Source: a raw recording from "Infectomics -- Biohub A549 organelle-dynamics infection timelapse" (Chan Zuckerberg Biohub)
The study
Live human A549 lung adenocarcinoma cells carrying a fluorescent organelle reporter were filmed on Mantis, a combined label-free and light-sheet microscope. The archive covers uninfected, Zika-infected and Dengue-infected cells; with this marker, uninfected and Dengue (MOI 5) fields are listed.

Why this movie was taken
It is one of eight uninfected control fields (no virus or vehicle), for comparison with infected wells. Top panel: fluorescence, green = TOMM20 (mitochondria), magenta = mCherry viral infection sensor. From general knowledge, not the record, such flavivirus sensors are anchored in the endoplasmic reticulum and move into the nucleus once cut by the viral protease. Bottom panel: label-free phase of the same field, one plane. There are 125 frames, 10 min apart, from 4 h to 24.67 h after the other wells were infected (taking the archive's hours post perturbation as the first frame); 0.185 µm per pixel. The fluorescence projection may not span the whole cell depth; it is shown at gamma 0.7 with fixed contrast, and the brightest parts can saturate. Bleaching, drift and focus are uncorrected. Fields of one well may overlap. The field was not chosen for any event and may be uneventful.

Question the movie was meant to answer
Without virus, how do the mitochondria, the sensor's distribution and the cells' shape and behaviour look over about 20 h, and does any of this change?

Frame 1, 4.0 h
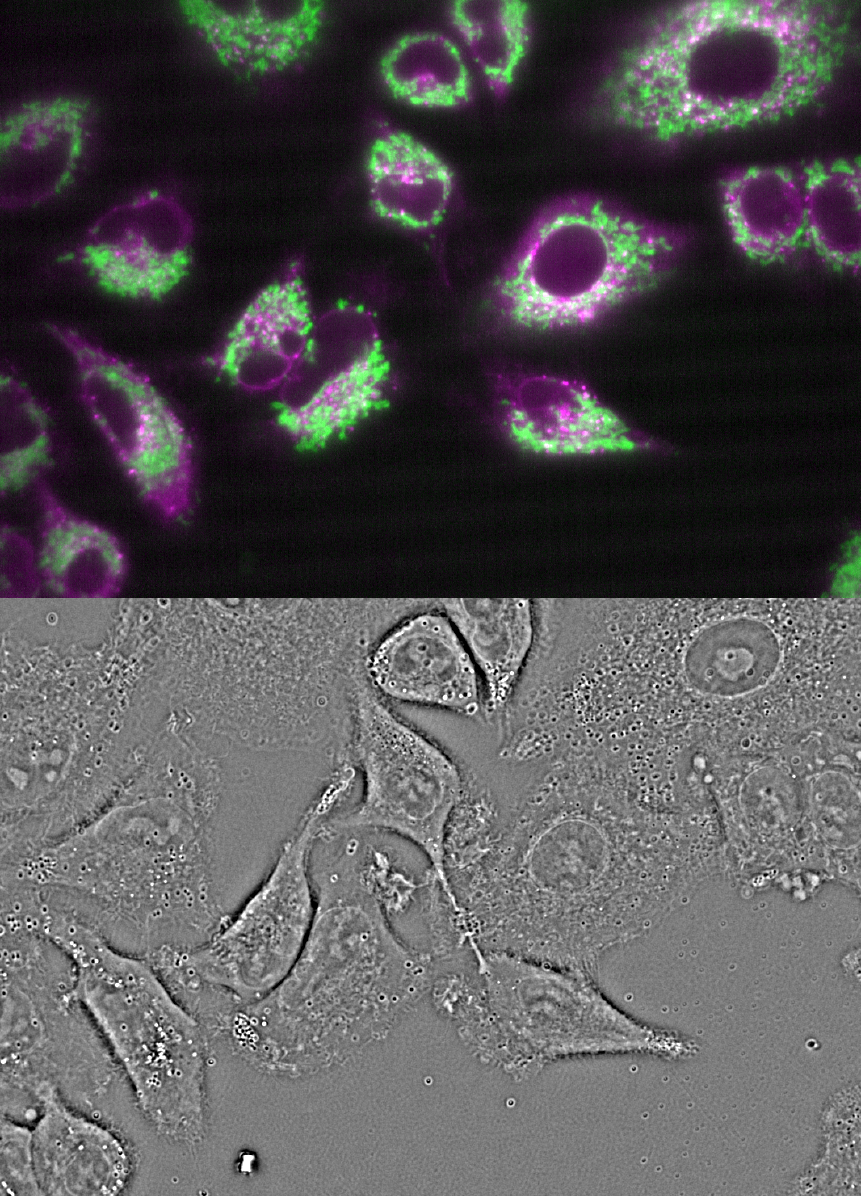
These A549 cells, a lung-tumour line related to alveolar epithelium, are attached, spread and interphase-like, with an intact nucleus in each cell whose centre is in view. They are sub-confluent, so those beside bare substrate have room to migrate and divide. Phase shows broad, thin lamellae around some cells, while others are spindle-shaped with drawn-out tails, a form typical of crawling cells.

TOMM20 belongs to the complex that imports proteins through the outer mitochondrial membrane, so it outlines mitochondria whether or not they are respiring well. Here they form dense networks of short tubules and grains around the nucleus, often massed on one side, and leave the thin margins nearly empty. Microtubule motors normally set this placement, and fusion and fission set mitochondrial length.

The sensor marks a reticular cytoplasmic haze, nuclear rims and bright juxtanuclear spots, which fits an ER-anchored protein; the spots may be Golgi, lysosomes or aggregates. Several nuclei also carry a weak, even signal. With no virus present, that is probably uncut sensor above or below the nucleus, or a little free mCherry, and it sets the baseline against which protease-driven nuclear entry must be judged.

The control asks how far migration, division and long imaging alone alter these patterns.

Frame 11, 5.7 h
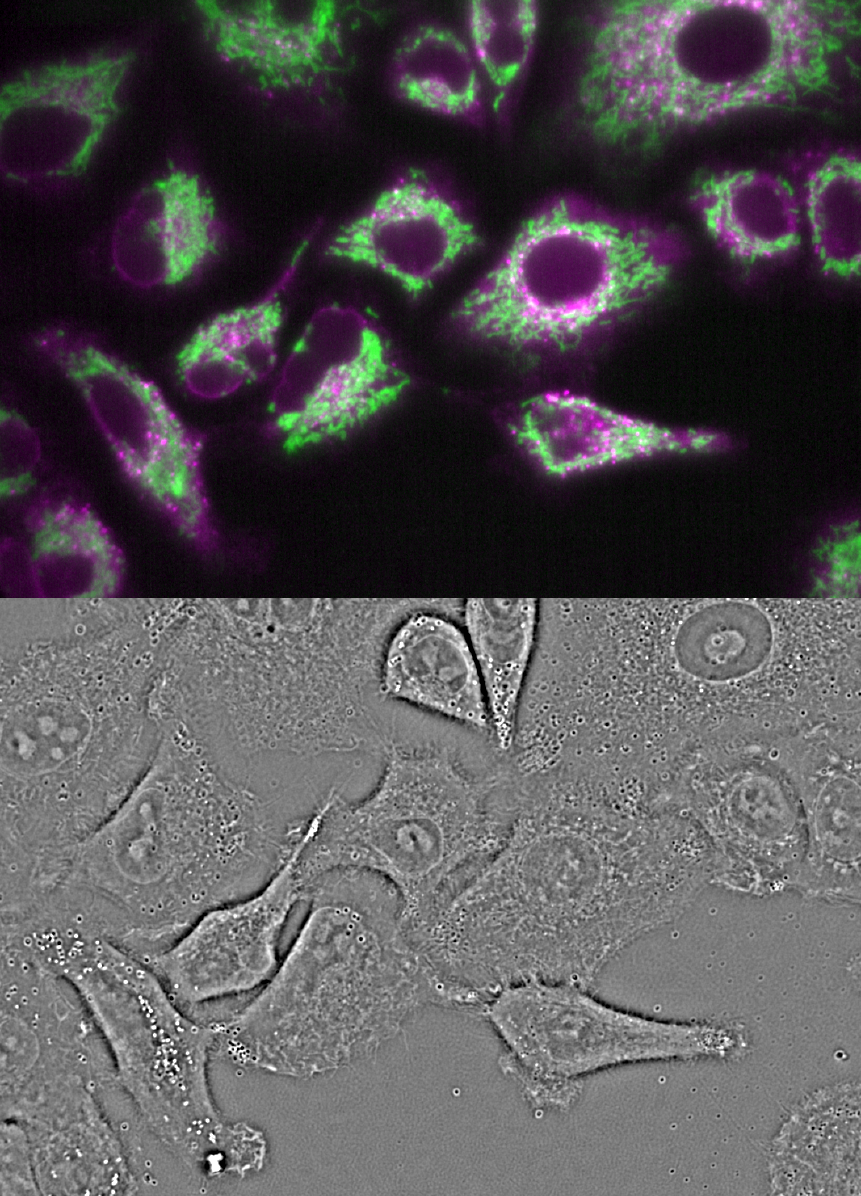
The cells are crawling and repolarising rather than dividing or dying. The central cell has released its long rear tail, mostly within the first 20 minutes, and flattened into a polygon, with mitochondria now surrounding its nucleus. The spindle cell beside bare substrate lengthens its process, and by about 5.3 h TOMM20-labelled mitochondria are strung along it, probably carried on microtubules. In the left-hand cell the mitochondrial cap has shifted around the nucleus to lie beneath a new lamella, leaving the nucleus nearer the concave edge, as expected if polarity has turned. The elongated lower-left cell extends a ruffling lobe that reaches a particle, which then moves toward the cell body, probably dragged by actin retrograde flow.

Mitochondria look more tubular in several cells. Cell flattening, recovery from handling with more fusion, or sharper focus could explain this, since part of the change comes immediately after the first frame.

The sensor shows no clear nuclear gain, so migration reshapes the cytoplasm without mimicking infection.

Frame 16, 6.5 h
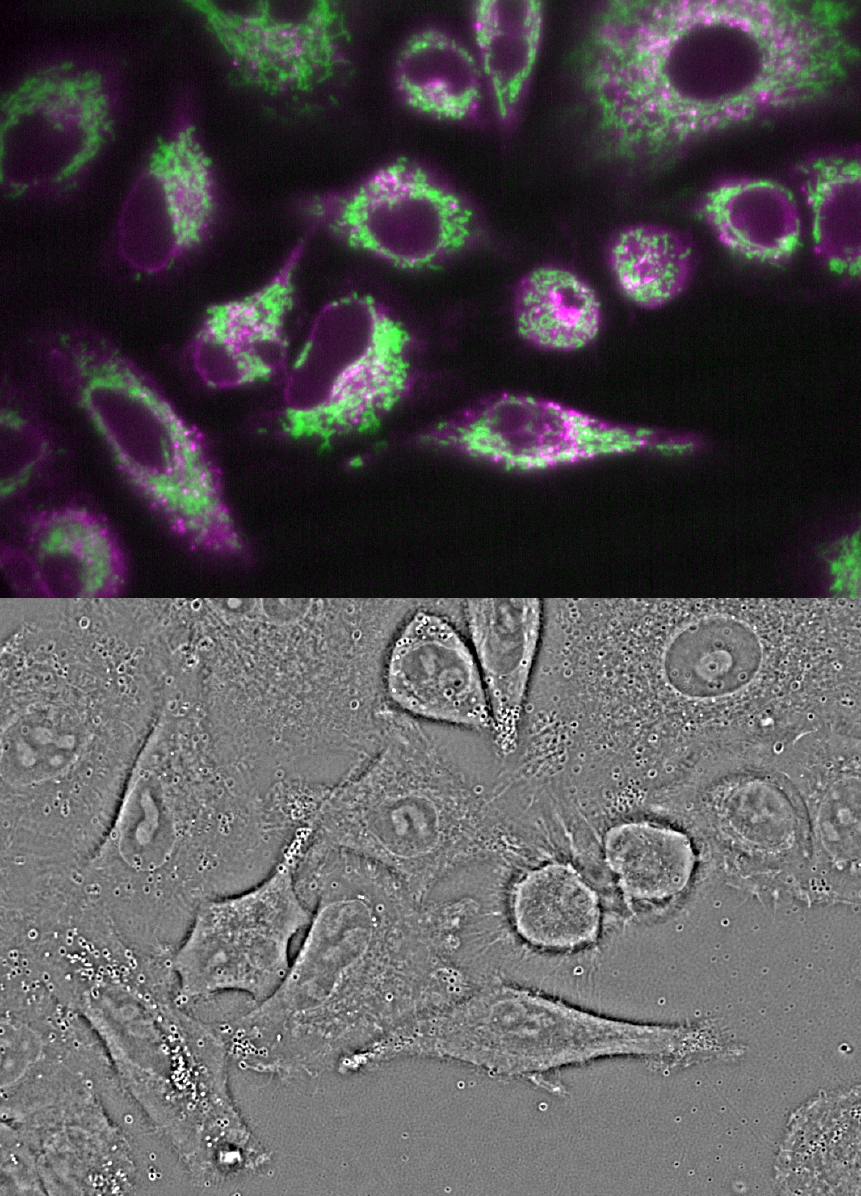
The broad cell right of centre has divided, the first mitosis seen here. It is still flat with a mitochondria-free nucleus at 6.0 h. By 6.2 h it has pulled in its margins, and sensor and mitochondria encroach on the nuclear area, so the envelope has probably broken down. At 6.3 h it is round, with a dark gap probably occupied by chromosomes. By 6.5 h two rounded daughters lie side by side, joined to the substrate by retraction fibres that probably preserve adhesion sites for respreading. Both inherit mitochondria, now short grains throughout the cytoplasm. In other cells CDK1-driven Drp1 fission does this, though rounding also compacts the network.

This gives a virus-free reason for the sensor to enter nuclear territory: the barrier dissolves, with no cleavage needed.

The spindle cell turns its ruffling blunt end into a second long process beneath its neighbour, becoming bipolar, while TOMM20 signal extends into the base of that process. Neighbouring nuclei still exclude mitochondria and keep their weak sensor baseline.

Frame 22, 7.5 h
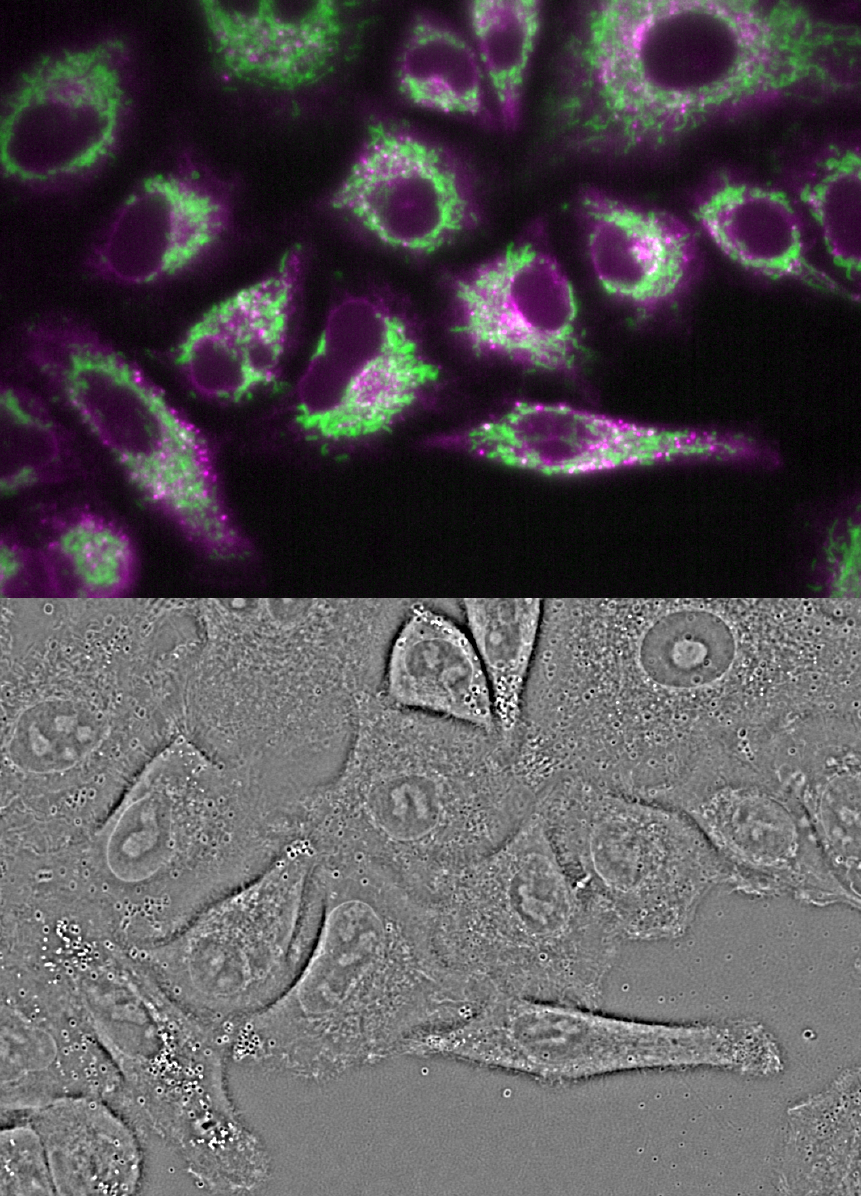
The two daughters have left mitosis and are rebuilding interphase order. The left one flattens within 10 minutes and its sister follows by about 7.0 h, with a dense speck between them that is probably the midbody. Each regains a smooth nucleus that excludes mitochondria, so the envelope has resealed. The sensor gathers in a dense mass on the nuclear side facing away from the sister, probably ER or Golgi around the old spindle-pole centrosome. The reformed nuclei hold only a weak, even sensor signal, so mitotic mixing was transient. Mitochondria quickly look tubular again; such speed suggests that rounding had compacted them, with renewed fusion perhaps adding length.

The spindle cell's bipolarity was brief. Mitochondria enter its rear process by 6.7 h, then withdraw as it shortens, while the opposite end broadens and advances over bare substrate, so one front has probably won. The star-shaped cell left of centre spreads as its tail shortens.

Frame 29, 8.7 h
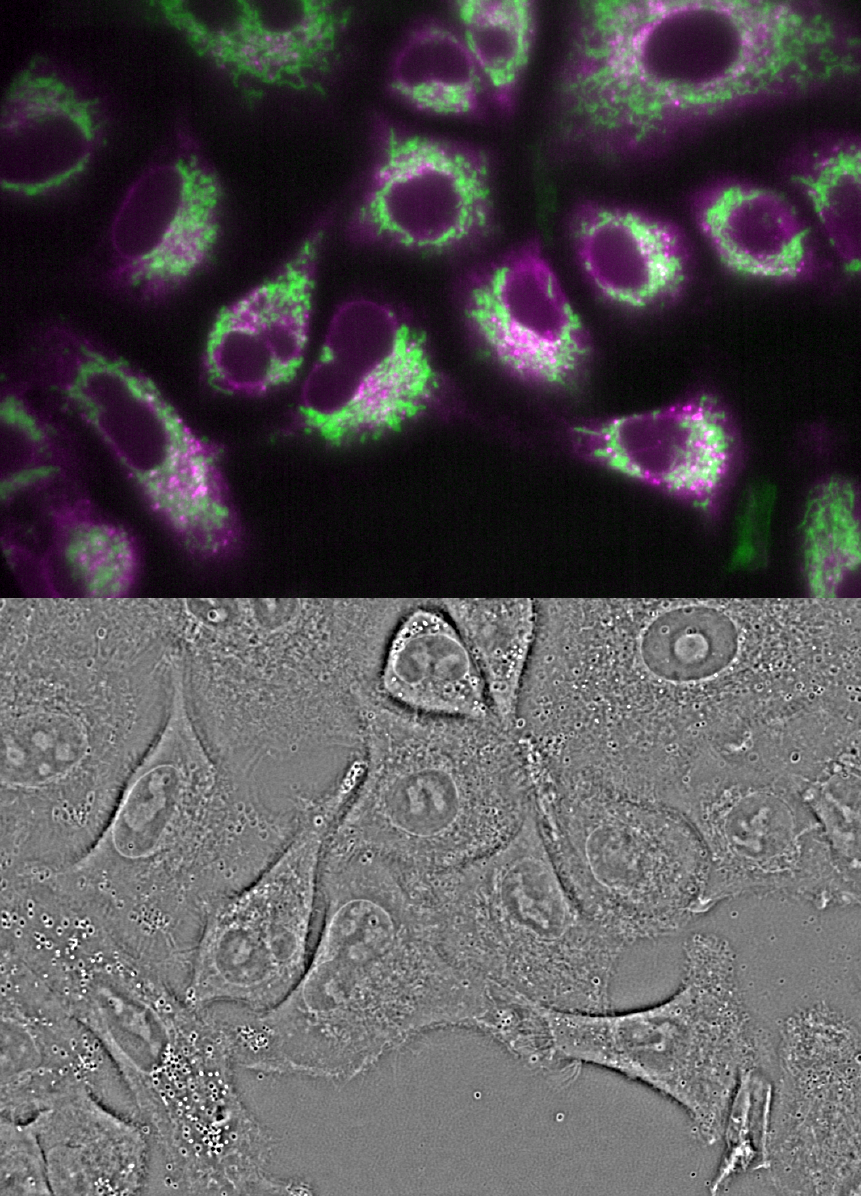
The spindle cell has committed to one front, supporting the earlier guess. Its leading end fans out by 7.8 h, splits into two ruffling lobes around 8.3 h and then widens into a broad lamella, while the rear narrows to a tail with retraction fibres. Lamellipodial actin probably advances the front as contractility and adhesion release pull in the rear. Mitochondria and sensor-positive spots shift from a long array to a mass ahead of the nucleus, probably along reoriented microtubules. The right-hand neighbour also advances, narrowing the gap; the weak rectangular TOMM20-channel signal there matches a phase-dense flake, probably autofluorescent debris.

The daughters' compact sensor masses loosen into the surrounding cytoplasm, as expected if ER and Golgi keep spreading after division. In the left daughter, mitochondria and sensor shift to the free-substrate side. The midbody-like speck is no longer distinct, but abscission is not proven. Nuclei still show no sustained sensor gain.

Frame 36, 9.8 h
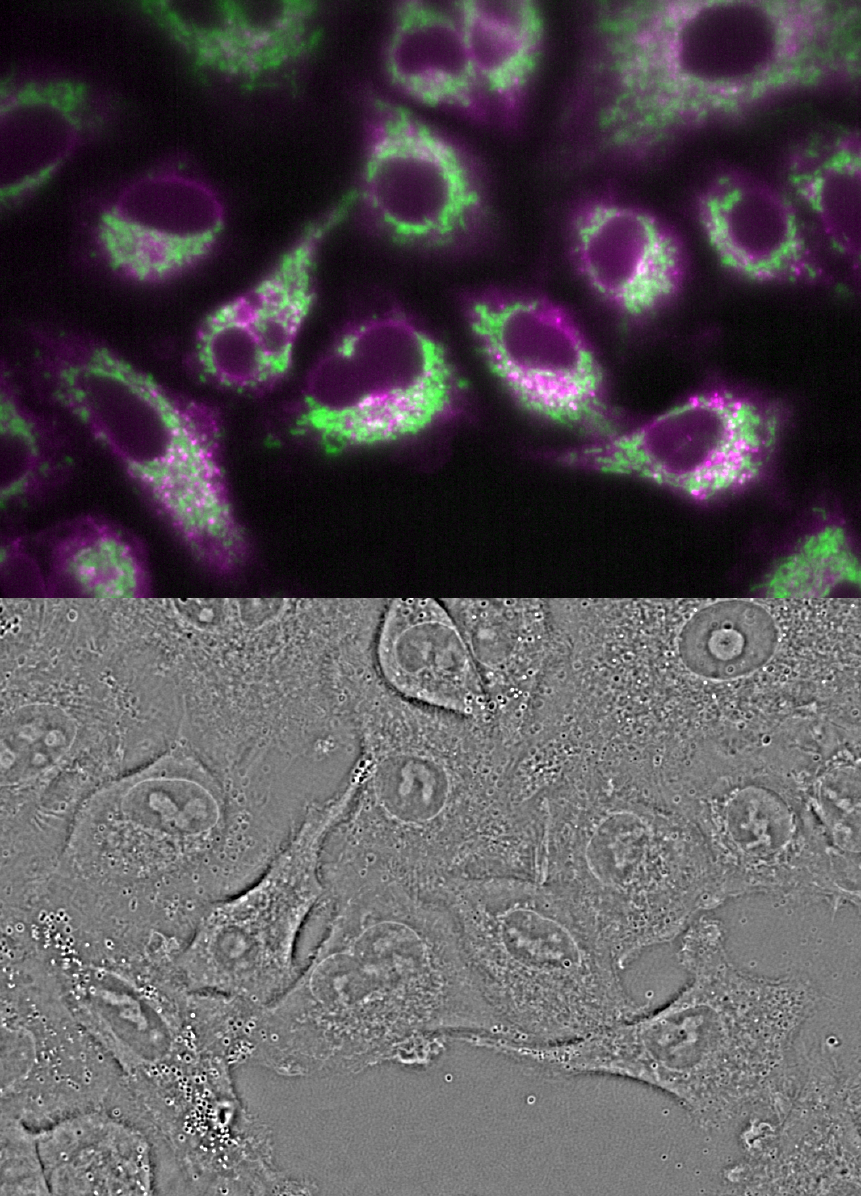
Rear release now drives the largest shape changes, repeating what the central cell did earlier. The left-hand cell holds its long tail at 8.8 h, shortens it by 9.0 h and has lost it by 9.2 h, when the body broadens. Such speed suggests adhesions gave way under actomyosin tension. Its nucleus turns, and mitochondria move from beside it to beneath it, so organelle polarity has followed the new shape. The star-shaped, lobed-nucleus cell next to it keeps its tail through the same period, so release is decided cell by cell. The left daughter also draws in its pointed rear, more gradually, and moves toward free substrate with mitochondria and sensor leading the nucleus.

The spindle cell keeps its front but steers: its lower lobe retracts by 9.3 h as protrusion continues toward the upper right. Its nucleus follows, its rear thins, and TOMM20 signal extends back into the tail base. The neighbour pulls back, so the earlier gap-closing was temporary.

Sensor brightens unevenly beside the left daughter's nucleus, probably overlying ER rather than nuclear entry. Blurrier mitochondria in the broad upper-right cell probably reflect focus.

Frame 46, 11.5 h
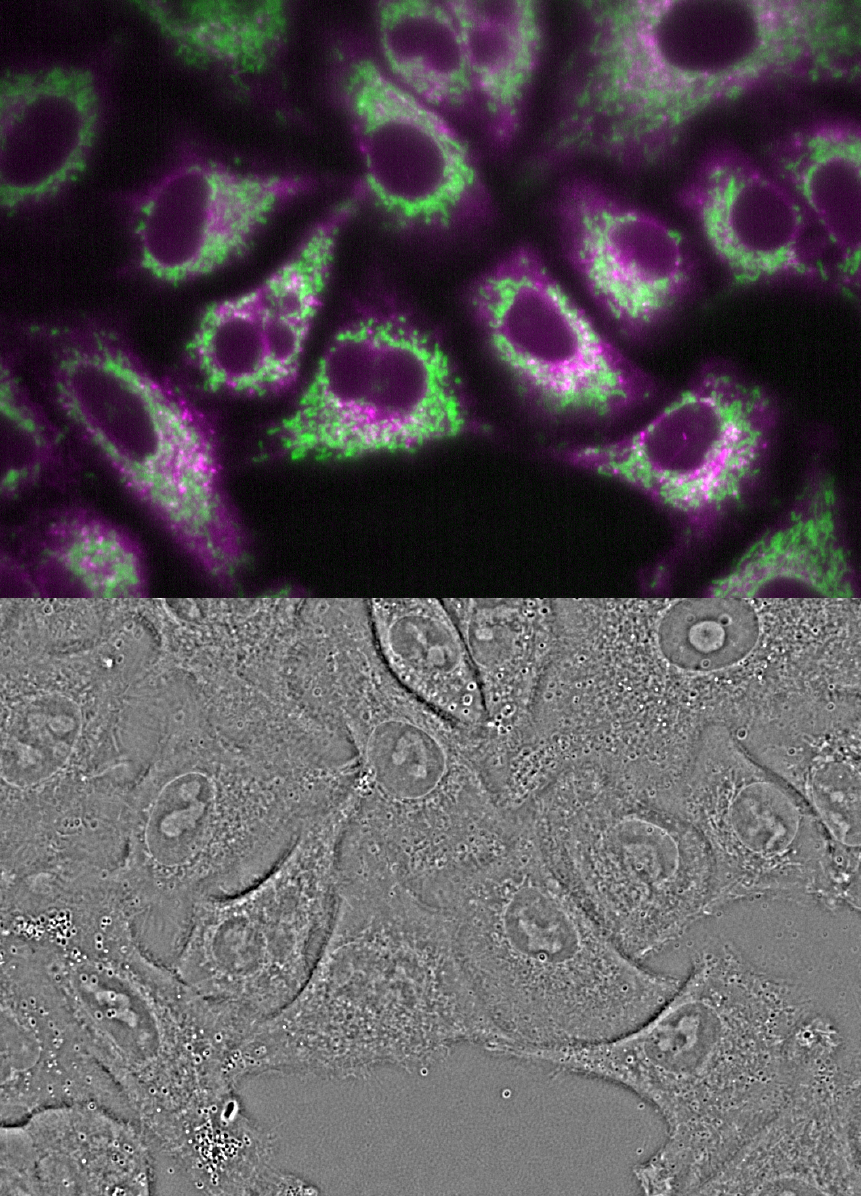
Migrating cells are spreading into the small gaps between neighbours, and organelle polarity again follows direction. The left-hand cell, whose mitochondria were capped beneath its nucleus until about 10.7 h, tilts its nucleus by 11.0 h and has it upright by 11.3 h, about a quarter turn that carries the cap to the side facing the central cells. A thin tail is left briefly on the opposite side around 11.0 h, so mitochondria now lie ahead of the nucleus as the body extends into the adjacent opening. Rotation through dynein and actin-linked nuclear forces probably drives this. The left daughter widens toward the spindle cell and largely closes the gap between them, while the spindle cell's nucleus barely advances, so its migration has slowed.

In the bottom-centre cell, mitochondria first occupy a notch in the lobed, possibly double nucleus, then line its far side by 11.0 h, though most remain toward free substrate.

The uneven sensor over the left daughter's nucleus has faded, favouring overlying ER rather than nuclear entry. No division or sustained nuclear gain appears.

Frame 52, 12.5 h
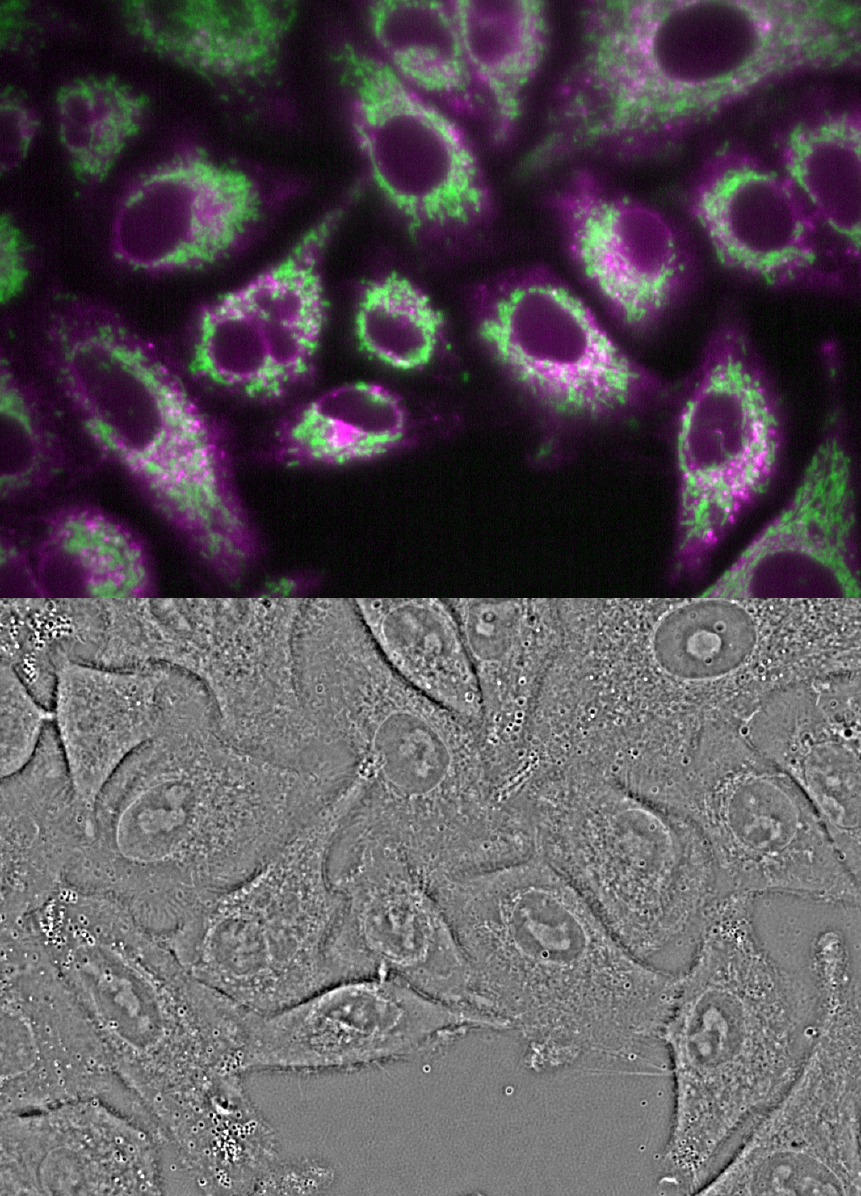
Two more cells have divided, so the control is still proliferating. In the bottom-centre cell, sensor and mitochondria invade the nuclear area by 11.7 h while the body is still spread, placing probable envelope breakdown before rounding. By 11.8 h it is round, with sensor concentrated at opposite sides of a mitochondria-poor centre, probably ER around the spindle poles. A furrow constricts it by 12.0 h, and by 12.2 h two daughters are flattening, each with granular mitochondria. Both have clear nuclei by 12.5 h; the lower also has a compact sensor mass away from its sister, as in the first division. Its nuclear notch had been there for hours before, so it was probably a standing nuclear shape rather than an early sign of mitosis.

The cell at the upper left edge rounds by 12.0 h, blebs as it divides around 12.3 h, and leaves respreading daughters joined at a narrow bridge, probably a midbody.

The spindle cell releases its tail by about 11.7 h and elongates downward, with mitochondria following: polarity has turned again. Interphase nuclei show no sustained sensor gain.

